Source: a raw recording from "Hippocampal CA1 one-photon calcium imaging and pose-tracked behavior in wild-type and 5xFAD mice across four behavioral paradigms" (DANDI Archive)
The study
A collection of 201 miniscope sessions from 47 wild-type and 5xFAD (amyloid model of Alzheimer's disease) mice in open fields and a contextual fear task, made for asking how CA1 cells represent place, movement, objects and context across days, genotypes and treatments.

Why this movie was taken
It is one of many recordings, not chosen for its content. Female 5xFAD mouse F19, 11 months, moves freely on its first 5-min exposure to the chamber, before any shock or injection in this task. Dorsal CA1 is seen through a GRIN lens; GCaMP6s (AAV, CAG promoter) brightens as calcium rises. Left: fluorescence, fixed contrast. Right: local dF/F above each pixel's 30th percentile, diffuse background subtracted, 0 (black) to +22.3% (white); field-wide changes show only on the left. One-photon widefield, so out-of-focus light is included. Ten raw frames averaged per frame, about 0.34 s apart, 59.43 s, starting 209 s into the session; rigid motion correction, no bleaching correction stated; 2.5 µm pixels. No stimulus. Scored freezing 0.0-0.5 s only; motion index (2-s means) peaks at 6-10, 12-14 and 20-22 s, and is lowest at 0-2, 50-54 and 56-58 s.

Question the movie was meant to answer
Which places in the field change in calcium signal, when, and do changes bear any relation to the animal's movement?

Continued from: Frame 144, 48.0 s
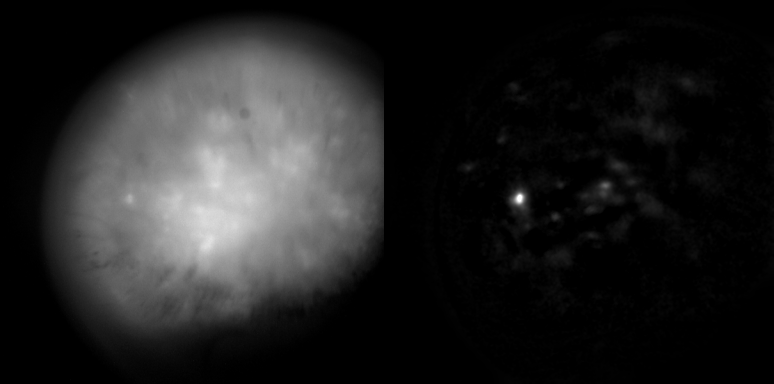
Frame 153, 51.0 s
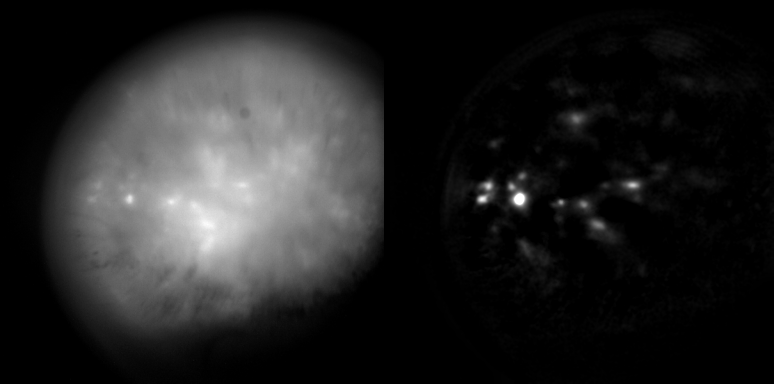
CA1 cells move from one isolated burst to staggered recruitment of several neighbours as the mouse enters one of its stillest periods. The cell that fired at 48.0 s stays saturated and its core widens until about 49.7 s, suggesting repeated bursts, then shrinks slightly by 51.0 s. A cell beside it joins by 49.7 s.

Across the old ragged ring, which finally clears, one compact cell jumps by 49.0 s, a second by 49.7 s and a third, blurrier one gains calcium until 51.0 s. A pair near the lens edge goes from barely visible at 50.4 s to bright at 51.0 s. The pair and the first cell across the ring also stand out in raw fluorescence, so a focus shift alone is unlikely, though a faint rim and crescent hint at some.

Like the bursting cell, the lens-edge pair occupies places that were active at 0.0 s, also a still moment, so part of the opening set of cells is probably firing again. A return to the same position or to the same resting state could do this; neither can be told apart here.

Motion is near its lowest from 50 s, so this recruitment does not need vigorous movement. In other work, sharp-wave ripples recruit CA1 cells during pauses, but a spread over two seconds suggests separate inputs.

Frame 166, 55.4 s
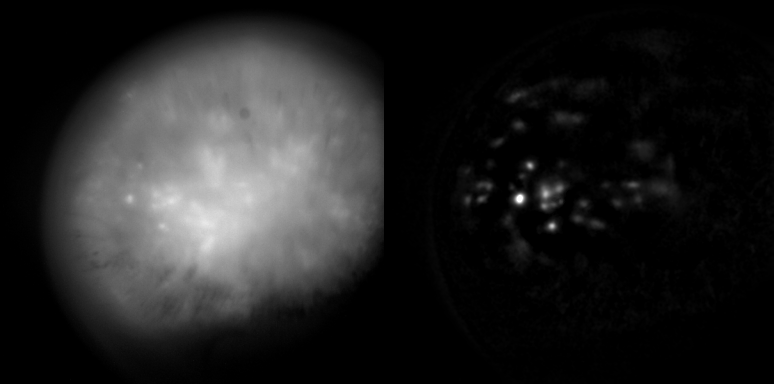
CA1 cells mostly clear calcium through the stillest seconds, then a local group fires together. The cell that burst at 48.0 s keeps a shrinking saturated core, and the pair near the lens edge and the cells across the old ring dim in place, as expected when firing slows. A few isolated sources still join: one by 51.7 s, another by 52.4 s, both then fading, so stillness does not silence the network.

From 54.1 s a compact cell rises, peaks near 54.4 s and begins to dim, suiting a brief burst. It lies where a compact source below the first recruited cluster was active at 0.3-0.7 s, so it too is probably a member of the opening set firing again. Beside it, a faint signal grows into several cores by 55.4 s, between the long-lasting cell and those across the old ring. Both also stand out in raw fluorescence, so neighbouring cells probably share excitatory input, though scattered light may exaggerate their overlap. Another compact cell joins at 55.4 s.

This recruitment follows the 50-54 s low but no listed motion peak, so a small posture or position change is only a guess. The coreless crescent near the lens edge at 52.4-54.1 s remains doubtful.

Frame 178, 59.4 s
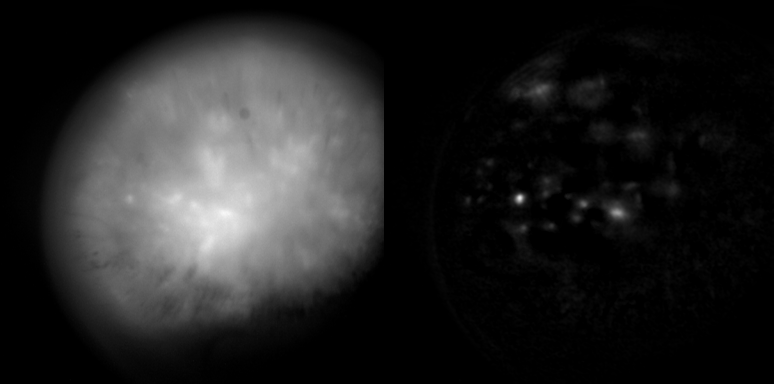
CA1 cells mostly clear calcium through another still period, until a source in the brightest patch becomes active. The local group that fired together at 55.4 s dims core by core in place, supporting a brief shared burst. The cell that burst at 48.0 s slowly loses its saturated core. Its raw fluorescence has fallen smoothly since about 50 s, with a time constant near 8 s and no renewed rise. The same cell also cleared slowly in the opening seconds, over about 6 s, so a large calcium load removed slowly may be enough, and continued low-rate firing is possible but not needed.

The new source is faint at 57.4 s, climbs until 58.8 s and then roughly holds, with raw fluorescence brighter there too. Repeated bursts in one or a few neurons fit its bright core; its surrounding haze could be neuropil or deeper cells.

Two coreless patches toward the lens edge also grow from 57.4 s and weaken slightly by 59.4 s, beside a streaked rim, so neuropil, glia or a focus shift remain possible.

The new source begins rising within the 56-58 s motion low and keeps climbing as movement resumes. Across this minute, CA1 activity passes among local sets of cells without consistently following movement intensity at the same moment; position coding and amyloid effects remain untested.

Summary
CA1 pyramidal cells integrate CA3 and entorhinal input. Their spikes admit calcium, which GCaMP6s reports with a lag and slow decay. Over this minute, activity passed among small sets of cells while most of the field stayed near baseline.

A neighbouring cluster built up calcium from 0.3 to 1.7 s and cleared; one of its cells then fired again at 5.0-6.0 s and 6.4-7.4 s and was still saturated at 9.4 s, while the other only declined. Further groups joined at 10.7 and 14.1 s. Staggered recruitment followed from 20.8 to 22.8 s, then a relay of bursts from 28.2 to 38.3 s. After mostly clearing calcium, the network showed an isolated strong burst at 48.0 s, several recruits from 49 to 51 s, a local group at 55.4 s and a last rise from 57.4 s.

Fast rises and slow fades in place suit bursts followed by calcium removal. Blurred glows may be deeper cells, neuropil or glia. Lens-edge rims remain unexplained: sideways shifts stay within about half a pixel and match them weakly, but focus or blood-flow changes were not measured.

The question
The movie answers this partly. Where and when calcium changes is fairly clear: compact sources, mostly between one lens edge and the brightest patch, change at different times (0.7, 6.0, 14.1, 22.2, 30.2, 38.3, 48.0 and 55.4 s), with weaker, blurred changes beyond.

The relation to movement is unresolved. Within the same 2 s, calcium rises do not follow movement (rank correlation about 0.1). Activity turned over at 6-10 s, mostly declined through 12-14 s, increased during 20-22 s and at the end of a strong bout at 28-30 s, but few cells joined during another at 24-26 s. Rises also came in motion lows (0.7, 51.0 s, and from 57.4 s). One 2-s step later the correlation is about 0.4, more than any circular shift of the motion record gives, which hints at a delayed link. But several lags were tried, the lens-edge rim shows a similar lag, and among other recordings two wild-type mice show the link while a later session of this mouse and another 5xFAD mouse do not. In APP/PS1 mice, amyloid raises CA1 calcium events during exploration and lowers them in quiet wakefulness (PMC9723144); whether that holds here, and any position coding, is untested.

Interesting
1. Part of the opening set of cells fired again near the end. The cell bursting at 48.0 s, the lens-edge pair at 51.0 s and the compact cell at 54.4 s lie where cells were active in the first second, and even without the 48.0 s cell the 50-52 s pattern resembles the opening more than any period from about 8 to 48 s does, apart from the first cluster's own decay. The mouse was still both times, but a third still period (56-58 s) resembles it less. The same place or a resting state may re-engage one ensemble; shared locations are fairly certain, the cause unknown. Extract cells across the session and align their events to tracked position and stillness.

2. The 48.0 s cell's signal lasted over eleven seconds, falling smoothly with a time constant near 8 s (about 6 s at the start), against a median near 4.4 s for other sources, a few of which were as slow. A large load and slow clearance may suffice; continued low-rate firing is possible. Decays in two wild-type recordings were no faster, so nothing here points to amyloid. Paired electrophysiology would separate firing from clearance, and plaque mapping would test for a local effect.

3. Neighbours often became active together or in close succession (0.7, 14.1, 55.4 s). Calcium rises correlate at about 0.2 for sources 25-37 µm apart and almost not beyond 60 µm, with similar or weaker values in other mice. Shared input or local excitability could explain this, but scattered light acts over just this range, so confidence is low to moderate, and cluster partners that peaked together later diverged. Repeat the test after source demixing, with shuffled controls, ideally using two-photon imaging.

